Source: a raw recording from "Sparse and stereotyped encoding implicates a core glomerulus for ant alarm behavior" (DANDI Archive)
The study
The authors image odour-evoked calcium in the antennal lobe, the brain's first smell centre, of living clonal raider ants (Ooceraea biroi). They ask how alarm pheromones are represented across glomeruli and how alike this is between individuals.

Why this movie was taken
It is one of many recordings, from the general odorant set; other recordings use alarm pheromones or paraffin oil (negative control). A 60-day-old line B worker (ie1-DsRed, ObirOrco-QF2, 15xQUAS-GCaMP6s) received 48% ethanol from 2.3 to 7.3 s. GCaMP6s in olfactory sensory neuron axons brightens as calcium rises. Right antennal lobe, two-photon; up is lateral and right anterior, though the picture may be rotated or mirrored. Left panel: fluorescence, dim planes brightened. Right panel: rise over the first two volumes, black 0% or less to white +150%; falls are not shown. Both are maximum projections of 8 of 33 planes (35-140 µm deep, 15 µm apart), so depths are merged. 40 volumes, about 1.2 s apart, 0-47.18 s; 0.385 µm per pixel. Sideways shifts were cancelled per plane; depth drift and bleaching were not corrected, and movement can cause speckle, patches or bright edges on the right.

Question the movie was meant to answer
Does calcium in the antennal lobe change with ethanol, and if so where and when?

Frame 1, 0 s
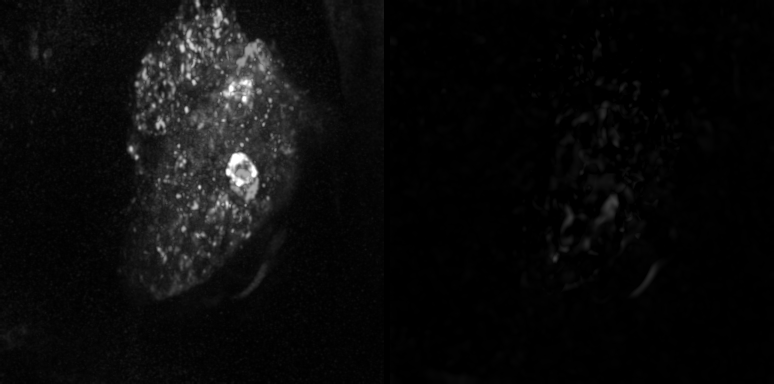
The right antennal lobe is at rest, about two seconds before ethanol reaches the antenna. In ants, olfactory sensory neurons send axons from the antenna into this lobe. Axons of neurons with the same odorant receptor generally converge on one glomerulus, where they drive projection neurons and local interneurons; clonal raider ants have about 500 glomeruli. Orco, the shared co-receptor, here drives GCaMP6s in the sensory neurons, so the signal reports calcium in their axons and terminals, while their partners stay unlabelled.

Labelled axons fill the elongated lobe with fine, granular fluorescence. One ring-shaped structure is much brighter, probably a glomerulus whose terminals line its rim, and a bright cluster lies nearer the coarsely speckled end. Their resting brightness could mean high calcium, more reporter or denser axons, so it does not show that they are active.

The response map is nearly black, with weak patches inside the lobe and a faint streak along a curved structure just outside it. This volume belongs to the baseline, so these patches are probably small fluctuations or movement between the two volumes. The test is whether ethanol, a general odorant, raises calcium in particular glomeruli, across the lobe, or not at all.

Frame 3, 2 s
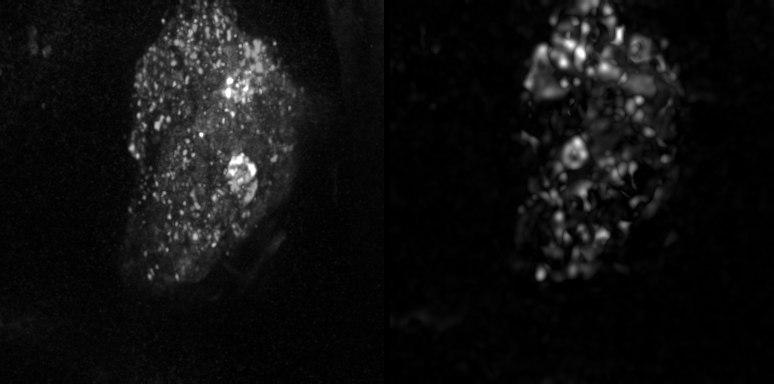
The antennal lobe has most likely moved in depth just as the ethanol valve opens, because its anatomy had begun to change before the odour was released. By 1 s the resting bright ring had already lost part of its rim and a new bright bead had appeared, and at 2.4 s the axons' grain has rearranged further, the ring has dimmed rather than brightened, and the lobe's far tip has dimmed. The map, nearly dark a volume ago, now shows patches across much of the lobe, strongest at the coarsely speckled end, and two ring-like rises, one at that end and one in the lobe's middle. Those rings could be glomeruli whose sensory terminals line the rim and take up calcium as spikes open voltage-gated channels.

The timing argues against an odour response. This volume starts about 0.1 s after delivery, whereas in another ethanol recording from the same ant, and in one from a different ant, glomeruli began to brighten only at about 5 s. The lobe's mean fluorescence has not risen either, as expected if different terminals are exchanged within each plane. If ethanol drives some axons, their glomeruli should brighten later in the pulse, at an unchanged depth, and fade over several seconds after it ends.

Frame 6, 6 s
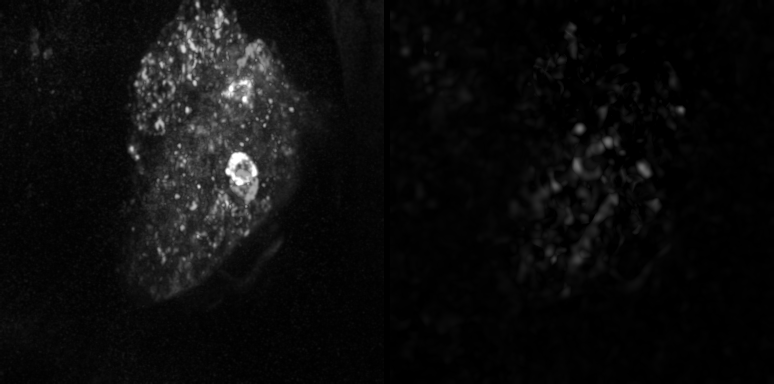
The lobe has most likely slipped back to its starting depth, so most of the apparent rise at 2 s was probably movement rather than a calcium response. The mosaic held almost unchanged through 5 s, then collapsed across the whole lobe within one volume, while ethanol was still flowing. Sensory adaptation or inhibition of the axon terminals by local interneurons could cut a response short, but GCaMP6s usually dims gradually over a second or more, and neither would restore anatomy. Here the resting bright ring closed again, the far tip reappeared and the axons' grain rearranged, all in the same volume. The curved structure outside the lobe had also risen at 5 s and then faded.

The two ring-like rises were therefore probably glomeruli shifted into the imaged planes. Weak patches remain in the middle and far half of the lobe. One small mid-lobe spot is now brighter in the fluorescence than at 0 s, although the tissue around it looks nearly the same; it could be the first sign of ethanol-evoked calcium in a few terminals, or imperfect realignment. No clear ethanol response is established yet.

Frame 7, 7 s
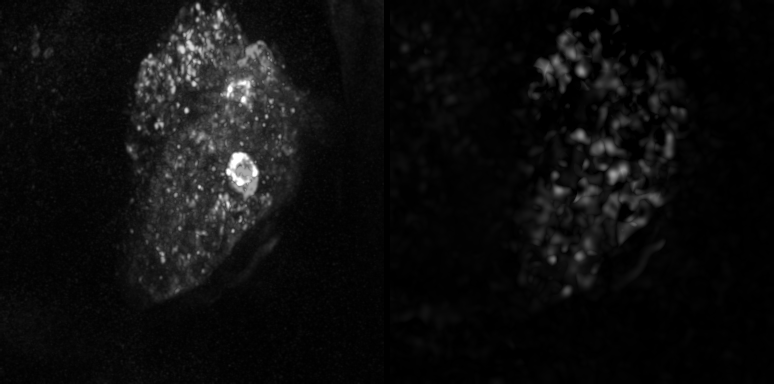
The antennal lobe has probably moved again near the end of the ethanol pulse, so this second broad rise is not yet an odour response. Patches spread within one volume from the middle of the lobe to both its speckled end and its far half. At the same time the axons' grain rearranges, small bright spots beside the resting ring disappear, and the curved structure outside the lobe brightens in the map. The ring stays whole instead of breaking up as it did at 2 s, so the shift is probably smaller or in another direction.

The weak patches left at 6 s do not simply grow. A couple near the lobe's middle have counterparts close by, but the arc of a ring there has faded and the patch beside the bright ring is no longer distinct. Sustained calcium entry in one set of glomeruli should have kept its shape. A modest ethanol response, perhaps delayed, could still be hidden beneath this movement; patches that outlast the next realignment would support it.

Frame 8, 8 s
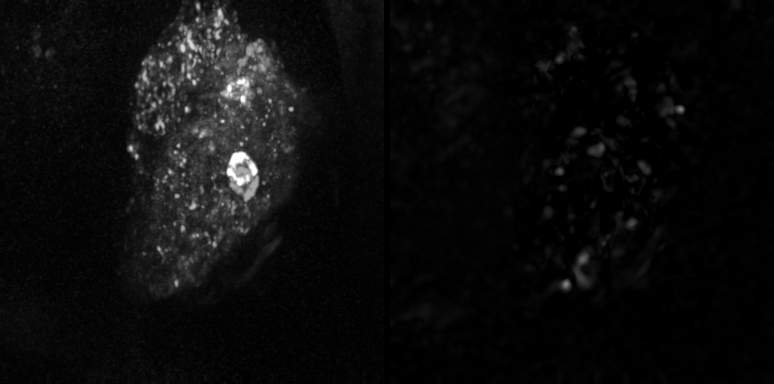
The lobe has most likely slipped back towards its starting depth, so most of the rise at 7 s was probably movement too. The broad mosaic collapses within one volume, just after ethanol ends at 7.3 s. An odour response could also end then, but calcium-bound GCaMP6s usually fades more slowly, and here the axons' grain rearranges across the lobe while the curved structure outside it dims in the map.

Two compact patches in the lobe's middle survive at nearly the same positions, though weaker than at 7 s, and they lie close to patches seen at 6 s. They outlast the realignment, so they are now the best candidates for sensory terminals with ethanol-evoked calcium, though a residual depth offset could also hold them bright. A spot at the lobe's edge, already present at 6 s, and an arc and spot near the far tip are weaker candidates. With the odour gone, a true response need not vanish at once: in other ethanol recordings from this set, including one of this ant, glomeruli peaked at about 7-10 s and took roughly ten more seconds to fade.

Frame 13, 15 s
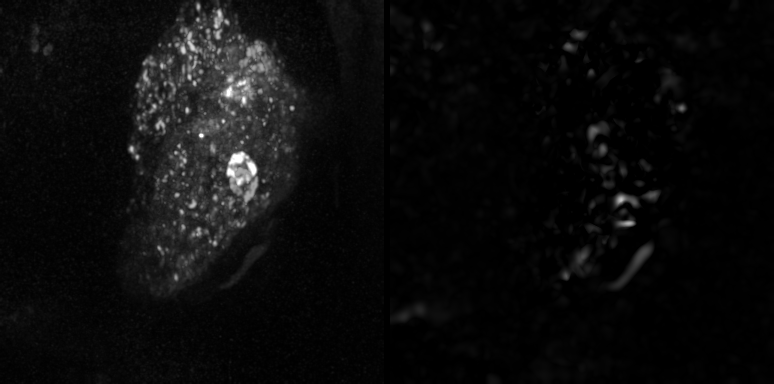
A small group of sensory terminals in the lobe's middle is now the best candidate for an ethanol response. The lower middle patch stays at its 8 s position and strengthens from about 25% to 55% above baseline by 13 s, then begins to weaken at 15 s. It is also visible in the fluorescence, as a spot about 3 µm long that is brighter than at rest, while the tissue around it barely changes. Calcium that builds during the pulse and lingers for several seconds would look like this, and ethanol responses in other recordings from this set last as long. A small depth offset could still contribute, and the spot is smaller than most glomeruli. Its upper neighbour was replaced by a broader patch slightly to one side, so that one is a weaker candidate.

Elsewhere movement dominates. A broken ring beside the bright resting glomerulus appears abruptly at 11 s, nearly disappears at 12 s and returns at 13 and 15 s, as the curved structure outside the lobe also brightens, weakens and recovers. Axon terminals could produce calcium bursts, but this shared timing, with the resting ring's interior changing, favours a glomerular rim shifting through the imaged planes.

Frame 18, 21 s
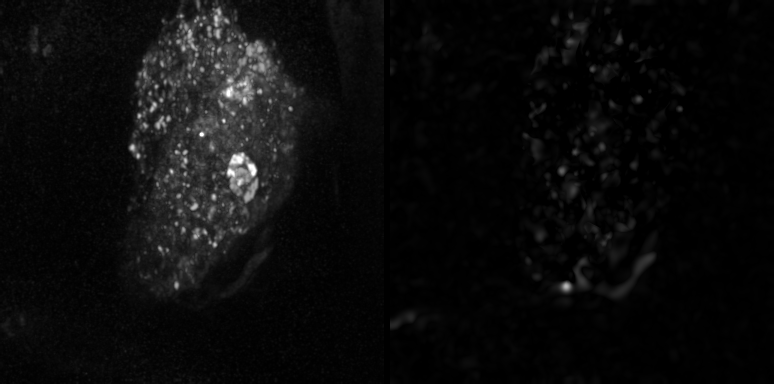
The candidate mid-lobe terminals are losing their extra calcium, some 8 to 14 seconds after the odour ended. The lower middle patch is still strong at 16 s, then weakens in almost every volume and has lost about two thirds of its rise by 21 s. Its surroundings stay nearly the same until 19 s, so the slow fall looks more like calcium clearing than like a single jump in depth; the lobe then begins to drift, which could account for part of the last step. Its course, from 6 s to beyond 18 s, resembles ethanol responses seen in other recordings from this set.

Other changes still fit movement. The broken ring beside the resting glomerulus collapses within one volume at 16 s, as the curved structure outside the lobe dims. That structure nearly vanishes at 18 s and returns at 19 s, when only part of the ring reappears, so different depths probably move unequally. By 21 s the lobe holds scattered weak specks and one compact bright spot at its far tip. Axon terminals there could have fired spontaneously, but the resting glomerulus's internal pattern and the grain have changed too, so newly exposed tissue is likelier.

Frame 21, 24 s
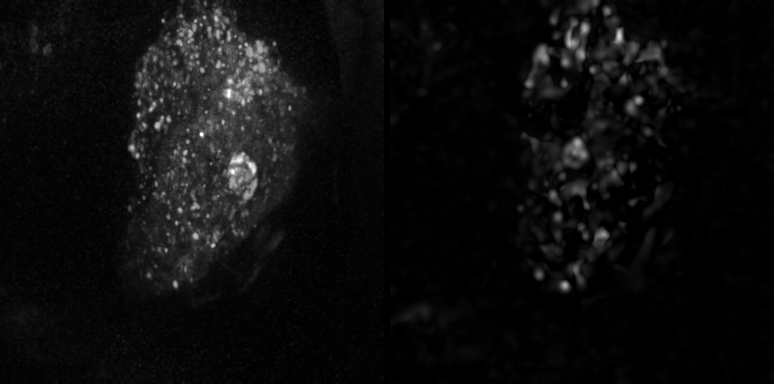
The antennal lobe has probably drifted, over several volumes, back to the displaced depth it held at 2-5 s, now about 17 seconds after ethanol ended. Weak patches build from 22 s, first near the speckled end and in the middle, then spread through most of the lobe by 24 s, and together they redraw the earlier mosaic almost patch for patch, only weaker. Meanwhile the bright resting glomerulus's interior compartments fill in, its neighbouring bright cluster dims, and the curved structure outside the lobe splits into strands and fades. The return of the whole pattern without odour supports movement as the cause of both mosaics.

One of the strongest rises is a rounded patch in the lobe's middle, growing from a small spot at 22 s to a textured, roughly glomerulus-sized shape where a ring had risen at 2 s. Its gradual growth would suit calcium building up in one glomerulus's terminals, perhaps spontaneously. But neighbouring patches grow alongside it as the anatomy changes, so the same glomerulus re-entering the imaged planes is likelier than a delayed ethanol response.

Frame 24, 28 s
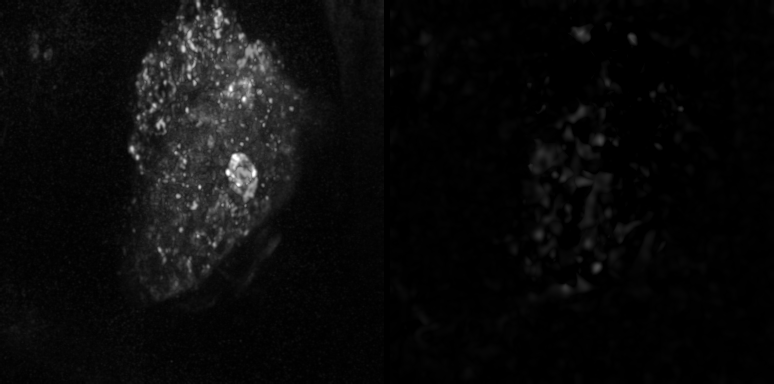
The antennal lobe has most likely slipped back close to its starting depth, so the rounded mid-lobe patch was probably displaced tissue. The patch and its neighbours hold nearly the same shapes from 24 to 27 s, then collapse together by 28 s, much as the mosaic did at 6 s. Spontaneous firing could sustain calcium in one glomerulus's terminals, but GCaMP6s would be expected to fade more gradually and not in step across the lobe. The anatomy switches in the same volume: the resting glomerulus's inner compartments reappear, its neighbouring cluster breaks up, the axons' grain turns streakier and the far tip sharpens.

The curved structure outside the lobe recovers in the map by 27 s while the mosaic holds, then dims with it, so its opposite change at 24 s was brief. Weak patches remain mid-lobe and toward the far tip and look like imperfect realignment. The small mid-lobe spot that had brightened from 6 s and faded after 16 s is now back near its resting brightness at almost the starting depth, as expected if ethanol-evoked calcium had cleared.

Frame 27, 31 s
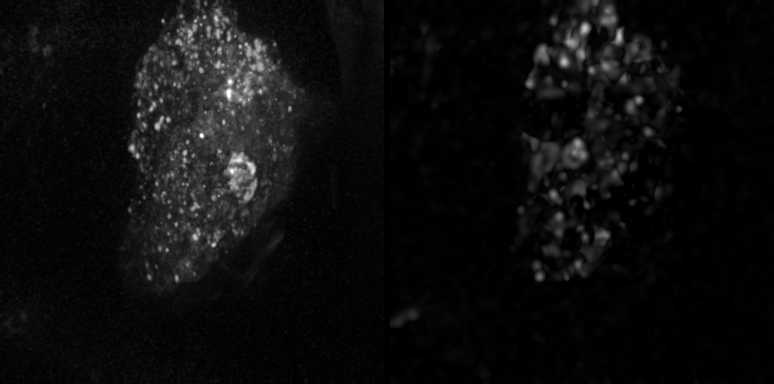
The antennal lobe is probably moving in depth again, about 24 seconds after ethanol ended, so this broad rise is unlikely to be an odour response. The leftover patches fade further at 29 s. By 30 s the axons' grain has become more dotted, the resting glomerulus's outline has opened on one side and the curved structure outside the lobe has brightened in the map.

The largest rise comes one volume later, at 31 s, when patches spread from the speckled end to the far tip but the anatomy changes less. That lag leaves room for calcium entering many terminals at once, perhaps spontaneously. However, the curved structure fades from the map as the lobe rises, as it did at 24 s, and a rounded, textured patch again appears mid-lobe, so a repeated displacement is likelier. A broad patch at the lobe's edge, present throughout, gains sharper borders by 30 s; its persistence could reflect terminal calcium or a lasting depth offset.

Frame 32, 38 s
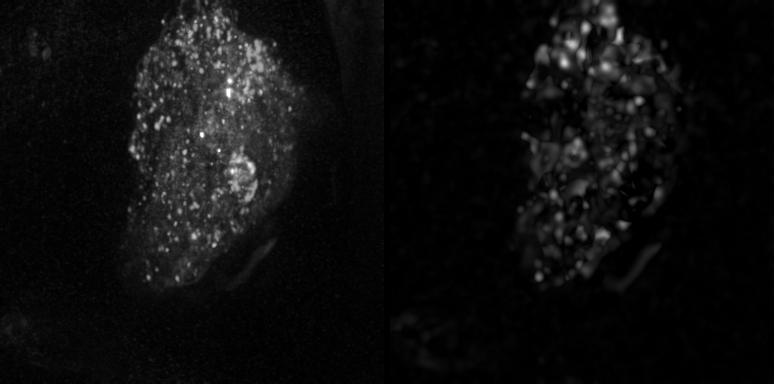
The antennal lobe has probably settled at a displaced depth, some 24 to 31 seconds after ethanol ended. The mosaic that rose at 31 s keeps most of its patches through 38 s, including the rounded mid-lobe patch and its neighbour at the lobe's edge. Sustained calcium in those terminals would also hold its shape, but most of the pattern is the one seen at 2-5 and 24-27 s, so the brain is probably returning to the same position. Nothing here resembles a response decaying after the odour.

The broad edge patch is an exception, because it was almost absent from the first mosaic; it could be a slow calcium rise or a lasting change in depth or tilt. The curved structure outside the lobe reappears in the map at 34 s, is strongest at 36 s and is still visible at 38 s while the mosaic persists, so different depths probably shift partly independently. By 38 s finer specks spread through the middle, as the resting glomerulus's interior changes and a small bright spot appears nearby. These changes suggest a further small shift, although local changes in terminal calcium cannot be excluded.

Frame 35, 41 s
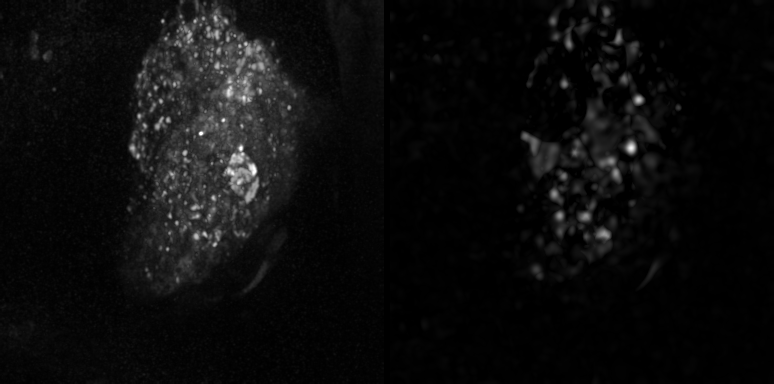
The antennal lobe has probably slipped partway back toward its starting depth, about 34 seconds after ethanol ended. The mosaic barely changes through 40 s, and the rounded mid-lobe patch even recovers a little, then much of it collapses within one volume at 41 s, most completely at the speckled end. In that volume the resting glomerulus regains its inner compartments, the bright spots between it and the speckled end fade, and the grain blurs toward the far tip. Calcium leaving the terminals would not rearrange anatomy like this.

The return looks incomplete: the patch at the lobe's edge and several compact spots keep their places. One newly intense spot matches a bright bead now visible at the resting glomerulus's margin; its terminals could have taken up calcium, but a bead brought into plane is likelier. The curved structure outside the lobe strengthened at 39 s while the mosaic held, again suggesting that different depths move partly independently.

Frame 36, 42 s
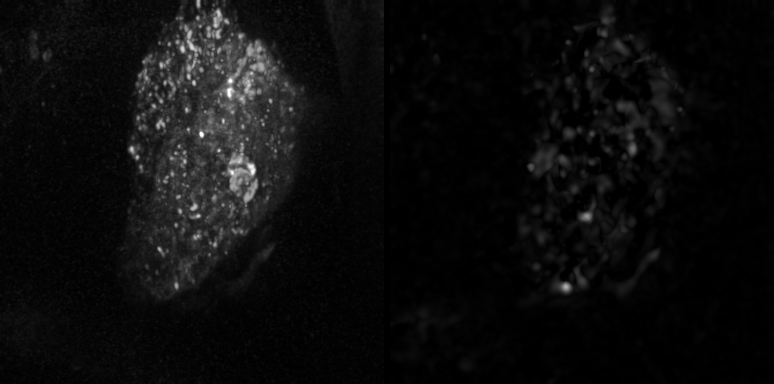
The antennal lobe has probably moved back further, about 35 seconds after ethanol ended, to a depth like that at 1 s but not the one at 0 s. Most of the compact spots weaken or vanish within one volume, while the resting glomerulus shows a nested ring again, the axons' grain turns streakier at the speckled end and the far tip sharpens. The map darkens because its baseline includes the 1 s volume, although the resting ring is still dimmer and less complete than at the start or at 28 s. The bead at that glomerulus's margin disappears along with most of its rise in the map, which supports a bead passing through the imaged planes over calcium uptake by its terminals.

Realignment is not perfect. The edge patch and one mid-lobe spot persist, though weaker, and a new spot at the far tip matches a bright point now visible there, so it could be exposed tissue or a brief local calcium rise. The curved structure outside the lobe changes shape and position rather than simply fading, again suggesting unequal shifts between depths. None of this resembles a delayed ethanol response.

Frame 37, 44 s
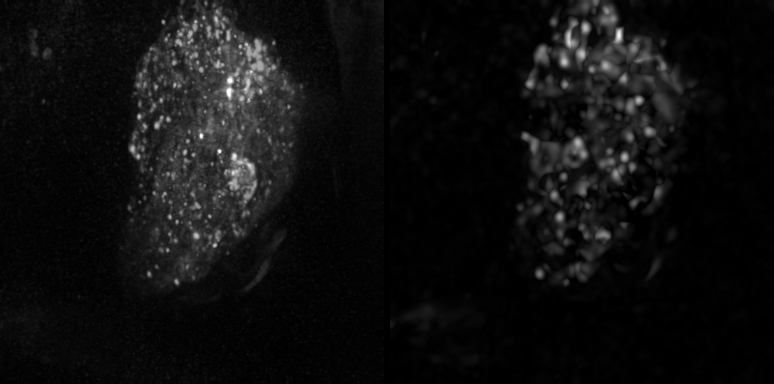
The antennal lobe has probably been displaced again, within one volume and about 36 seconds after ethanol ended, so the return at 42 s did not last. Patches rise from the speckled end to the far tip in the arrangement seen at 2-5, 24-27 and 31-40 s, including the same ring-shaped, roughly glomerulus-sized one mid-lobe beside the lasting edge patch. Synchronous spontaneous firing could load many axon terminals with calcium this fast, but it would not reshape anatomy. Here the axons' streaky grain turns dotted, the resting glomerulus loses its nested ring for a granular interior, and bright beads reappear beside it. The curved structure outside the lobe shifts and splits into thin strands, much as at 24 s.

Such repeated switching between positions could come from the living ant's head or gut muscles, or from haemolymph pressure, pushing the brain, though neither is visible here. The mid-lobe ring is therefore probably a glomerular rim entering the imaged planes, not a late odour response.

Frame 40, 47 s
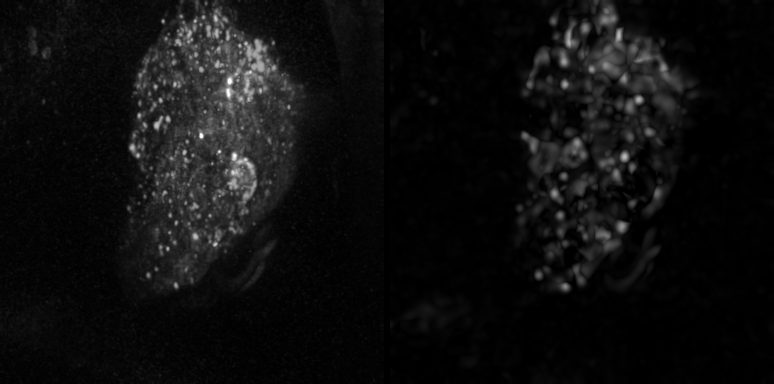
The antennal lobe has probably stayed at its displaced depth to the end of the recording, about 40 seconds after ethanol ended. The mosaic that jumped up at 44 s keeps nearly all its patches through 47 s, including the mid-lobe ring and the lasting edge patch, though many are weaker by the last volume. Terminals slowly clearing calcium could dim like this, but so could bleaching or a slight shift. A slight shift is likely: the bead beside the resting glomerulus fades as that glomerulus's curved rim becomes clearer, and a compact patch appears at the lobe's margin at 46 s. The curved structure outside the lobe becomes a hooked strand at 46 s, then several parallel strands.

Overall, the broad rises track movement: the strongest, at 2-5 s, began too early for the odour and recurred without it. One small mid-lobe spot behaved differently, brightening from 6 s at nearly the starting depth, peaking at 13 s and fading over about ten seconds. It is a possible ethanol response in a few terminals, but one spot in one moving brain does not establish it. Other small or brief responses, or a fall in calcium, could still be hidden.

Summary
In the ant antennal lobe, olfactory sensory neurons deliver odour information to glomeruli. GCaMP6s reports calcium in their axons, which rises when spikes open calcium channels in the terminals. Here most of the lobe's changes probably reflect brain movement in depth; one small spot may reflect signalling.

The map was quiet at 0 s, but the anatomy had begun to shift by 1 s. A mosaic of rises, the strongest of the movie, appeared at 2 s, around ethanol onset, then collapsed at 6 s with ethanol still flowing. A different broad rise came at 7 s and had largely gone by 8 s. A broken ring beside the bright resting glomerulus came and went from 11 to 16 s. Almost the same mosaic as at 2-5 s returned at 24-27, 31-40 and 44-47 s, long after ethanol ended at 7.3 s.

A mid-lobe spot about 3 µm long brightened from 6 s, peaked at 13 s, faded through 21 s and was back at rest by 28 s.

Most large changes coincided with rearranged axon grain and an altered resting glomerulus. The lobe came close to its starting depth at 6 and 28 s, but was displaced again at the end.

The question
The movie gives no firm answer, but it holds one candidate. The mosaics are not good evidence for ethanol: the first began about 0.1 s after delivery, whereas responses in two other ethanol recordings began at about 5 s, and it recurred three times without odour. The lobe's mean fluorescence did not rise with it.

The mid-lobe spot fits better. It rose during the pulse to about 55% above baseline while its surroundings barely changed, and its slow fade resembles ethanol responses in those other recordings. A residual depth offset remains possible, and no matching rise was found at that place in this ant's other ethanol recording. There, a ring-shaped glomerulus near the speckled end brightened from about 5 s, peaked near 8 s and faded over roughly ten seconds. The bright cluster at that place here shows no such rise, perhaps because the planes cut it at another depth. A weak or movement-masked response elsewhere remains possible, and the map hides falls. One trial cannot show whether ethanol is effective.

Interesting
1. A rounded, glomerulus-sized structure rises at the same mid-lobe position at 2-5, 24-27, 31-40 and 44-47 s, along with most of the mosaic. The brain probably revisits one displaced position; one glomerulus firing spontaneously is much less likely. A broad patch beside it at the lobe's edge is almost absent at 2-5 s but lasts from about 25 s, so it may be a slow calcium rise or a lasting tilt. A calcium-independent red marker in the same axons, with depth-registered imaging, would separate these; filming the head and gut muscles could reveal the cause.

2. One glomerulus is exceptionally bright at rest, with a ring and inner compartments. It could have dense innervation, more reporter or high resting calcium. Its distinctness is clear, its cause unknown. Comparing several ants, staining GCaMP protein and silencing antennal input would help.

3. A curved structure outside the lobe splits into parallel strands and often changes out of step with the mosaic. It could be a trachea, nerve or sheath tissue shifting independently; its identity is a guess. Imaging ants without GCaMP would test for autofluorescence, and neuronal and tracheal stains could identify it.

